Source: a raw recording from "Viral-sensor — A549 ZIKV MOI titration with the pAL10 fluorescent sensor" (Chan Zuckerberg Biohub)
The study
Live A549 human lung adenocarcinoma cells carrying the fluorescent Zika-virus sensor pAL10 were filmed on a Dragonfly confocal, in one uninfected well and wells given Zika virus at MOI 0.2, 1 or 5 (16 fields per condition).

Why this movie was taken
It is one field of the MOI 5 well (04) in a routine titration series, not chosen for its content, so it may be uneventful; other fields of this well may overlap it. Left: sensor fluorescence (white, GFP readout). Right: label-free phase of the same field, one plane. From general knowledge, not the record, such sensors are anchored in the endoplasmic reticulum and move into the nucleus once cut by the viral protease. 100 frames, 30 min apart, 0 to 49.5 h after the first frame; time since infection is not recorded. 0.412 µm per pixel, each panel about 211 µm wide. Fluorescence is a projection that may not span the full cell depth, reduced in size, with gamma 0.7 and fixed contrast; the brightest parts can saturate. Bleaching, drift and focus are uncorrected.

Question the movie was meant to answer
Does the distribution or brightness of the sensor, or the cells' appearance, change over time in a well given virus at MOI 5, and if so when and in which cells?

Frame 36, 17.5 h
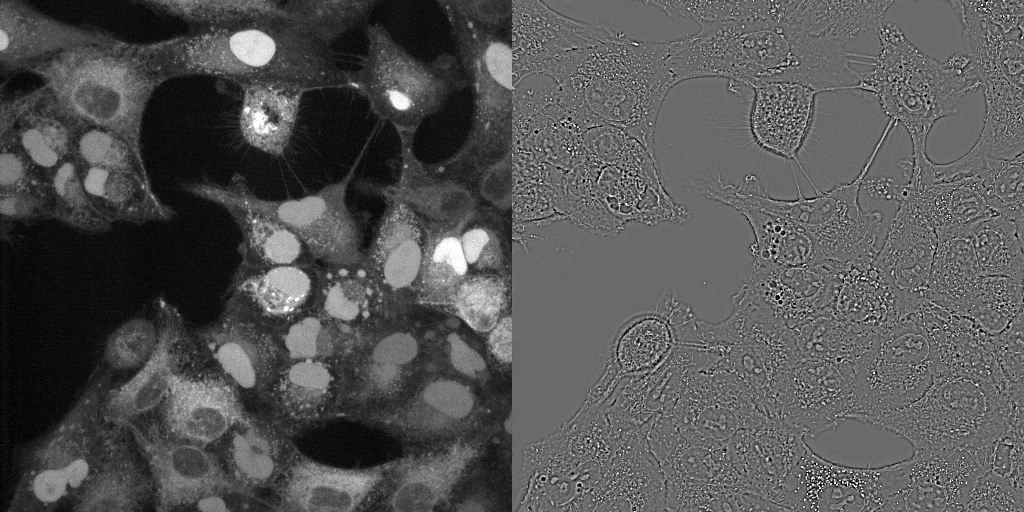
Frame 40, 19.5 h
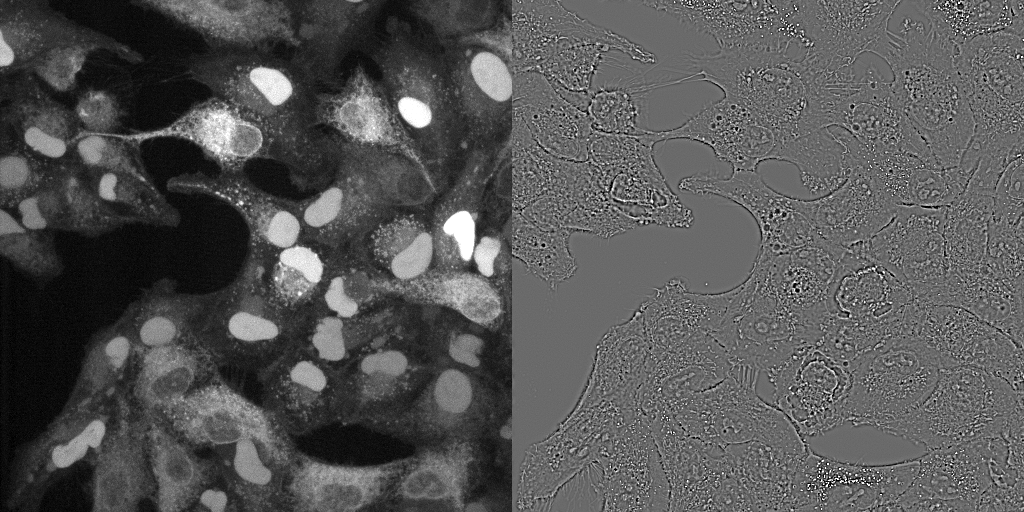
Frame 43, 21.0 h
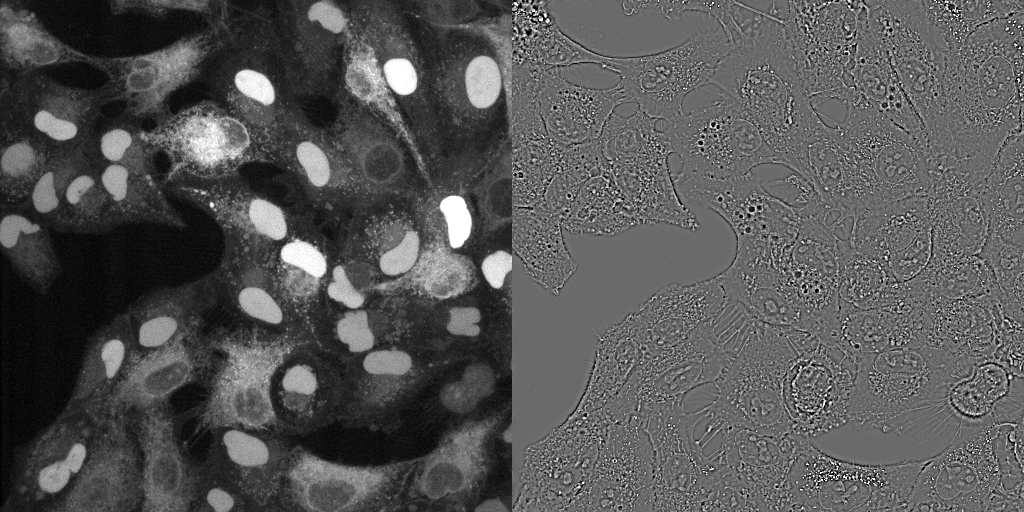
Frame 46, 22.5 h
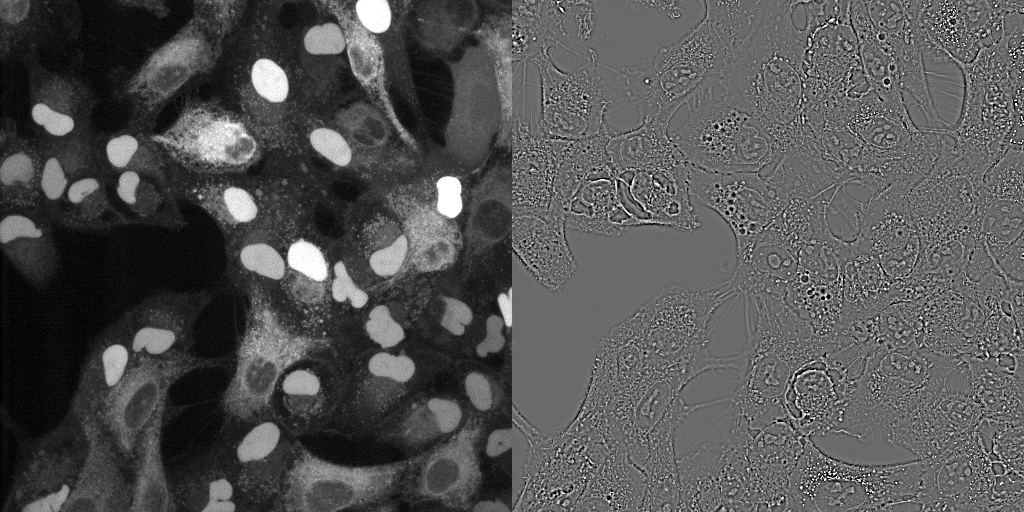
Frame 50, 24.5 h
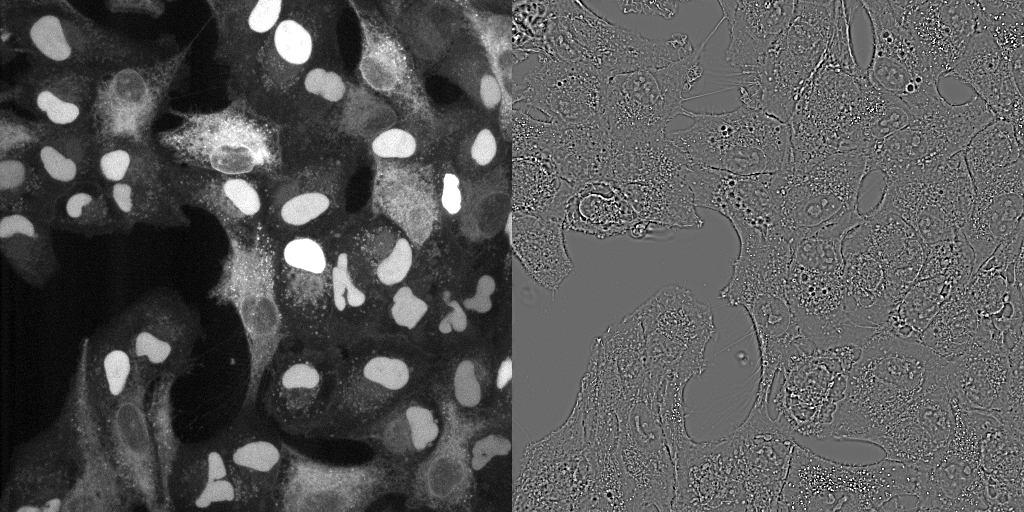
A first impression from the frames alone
Smooth, roughly nucleus-sized perinuclear body that keeps dim GFP and moulds the converted nucleus. Seen: beside many filled nuclei lies a rounded, smooth-edged, dim GFP zone, often ringed by puncta. The adjoining nucleus is indented into a cap or crescent (17.5-22.5 h). A similar faint oval stays beside the same kind of nucleus for hours (25-33.5 h, again at 42 h). The uncut cells show no comparable body. Known: flavivirus replication membranes gather beside the nucleus. Inference: the body may be a coalesced replication compartment that retains membrane-bound sensor or protein fragments, so one GFP channel might report both protease activity and compartment growth. Its regular shape and single copy per cell are striking. A Golgi or centrosomal region, or a vacuole, could look similar.

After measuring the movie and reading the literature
Likely Zika membrane factory beside filled nuclei
In one Zika-treated well, many cells with a sensor-filled nucleus keep a dim, compact patch beside it; its shape fits the known viral replication compartment, but uninfected cells often have looser bright patches there and no stain was used to identify it.

Zika virus rebuilds the endoplasmic reticulum (ER), the membrane to which sensors of this type are generally anchored. Is the dim body beside many filled nuclei that rebuilt ER? The stains that would settle it do not exist here, and the main control came out partly against the idea: the same detector found a perinuclear zone in 35 of 45 converted cells and in 33 of 48 uninfected cells. A bright region beside the nucleus is therefore ordinary in these cells.

What differs is form. Compact zones were more frequent in converted cells, 30 of 45 against 20 of 48, and their edges were sharper, a step of 1.39-1.55 against 1.17-1.26. By eye, rounded edged zones, often fringed by puncta, lie against cap or crescent nuclei from 17.5 h to about 43 h. They are usually single and cover about 0.6-0.75 of the nuclear area. The pattern repeats in a second field of the same well; MOI 1 could not be tested.

Following five hand-picked cells back, all five had a patch beside a still-dark nucleus at 9.5-12.5 h, and the nucleus overtook it 4-7 h later as the patch dimmed. The dim body is, by inference, a drained remnant rather than something that grows after conversion. Whether the early patch is virus-made is untested, given the controls. The first reader's statement that uncut cells show no comparable body is not supported.

Moulding is convincing only in individual cells. Strongly dented nuclei were more frequent among converted cells, but median shape was nearly equal and the groups were outlined differently. Dents faced the bright side in 62-71 of 141 nucleus-frames, 47 by chance, with some frames clearly opposite.

I put the perinuclear Zika replication compartment at about 70%, mainly because it is well described: most ER in one body beside a bean-shaped nucleus in astrocytoma cells (PMC8699624), one-sided replication vesicles in about 80% of infected A549 cells at 24 h (PMC13288479), and live ER clusters converging at the nucleus. A dengue study with a similar sensor already linked nuclear signal to perinuclear ER increase. The main rival, about 20%, is the ordinary Golgi-centrosome region that looks compact once the cytoplasm dims. Projection through a thick perinuclear region adds brightness in any cell, and glare biases dent angles; neither alone explains a patch seen before filling.

The record has no paper. Little is new. Blind scoring of patch onset in infected and control fields, with NS3, dsRNA and Golgi stains at the end, would decide it.

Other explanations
1. Ordinary Golgi/centrosome ER-rich region, made to look compact as the rest of the cytoplasm dims: about 20%. For: detected in 33/48 uninfected cells; the five early patches could be this; loss of cytoplasmic signal alone could sharpen an edge. Against: fewer compact (20/48 v 30/45) and softer edges (1.17-1.26 v 1.39-1.55) in uninfected cells. Partly overlaps the favoured reading, as published compartments form around the centrosome.
2. Separate lysosomal, autophagic or aggresome body: about 5%. For: ring of puncta. Against: no positive marker; PMC13288479 treats the aggresome-like cluster in A549 as the viral cluster itself.
3. Engulfed or overlapping cell, or vacuole: about 2% overall. One flat-capped cell has a rounded phase outline and dark halo and may be this. Most zones are brighter than cytoplasm and granular in phase.
4. Projection, thickness, glare or display: about 3% as the sole cause. Projection sums depth, so a thick perinuclear region looks brighter in any cell, and may explain part of the 33/48. Glare biases dent angles. Saturated pixels under 2.5%, and the patch is visible before nuclei are bright.

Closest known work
PMC8699624 (passages opened), nearest: ZIKV in SNB19 cells condenses ER into one toroidal or spherical compartment beside the nucleus (79% of infected cells at 24 h), nucleus 'typically distorted into a concave bean-like shape'; the Figure 1 caption suggests it shows this. Same: one perinuclear ER body, dented nucleus. Differs: fixed and stained, other cell line.
PMC13288479 (opened): A549; about 80% of ZIKV-infected cells with one-sided replication vesicles at 24 h, aggresome-like. Differs: fixed; mock ER described as symmetric, unlike the patches seen here.
PMC9640912 (opened): FlavER, an ER-anchored protease-released nuclear sensor with a second ER colour; nuclear signal correlates with perinuclear ER rise in live dengue-infected U2OS. Differs: two colours, dengue; no single-body or dent analysis in passages read.
PMC10754076 (opened): live ZIKV ER clusters merge into a perinuclear main compartment. Differs: no protease-sensor timing in passages read.
PMC13517270 (opened): NS3 alone builds a similar structure.
PMC5915449, PMC8435300 (abstracts only): EM of ZIKV factories.
Left as possibly new: only the patch-then-filling order in single cells with one colour, 5 hand-picked cells.

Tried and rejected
Presence of a perinuclear zone as an infection sign: rejected, 35/45 converted v 33/48 uninfected. Moulding as a population rule: rejected as unproven, dent-angle test mixed. Median solidity as proof of dents: rejected, nearly equal. First nucleus threshold: meaningless in controls, replaced. Sector contrast (max/median): uninfected medians 1.27-1.49, above 1.6 in up to 0.30; five pre-conversion cells 1.76, p = 0.019, not evidence because those cells were chosen for having patches. MOI 1 comparison: too few nuclei. Corrected from my first draft: patch 1.8-2.3x cytoplasm, overtaken after 4-7 h.

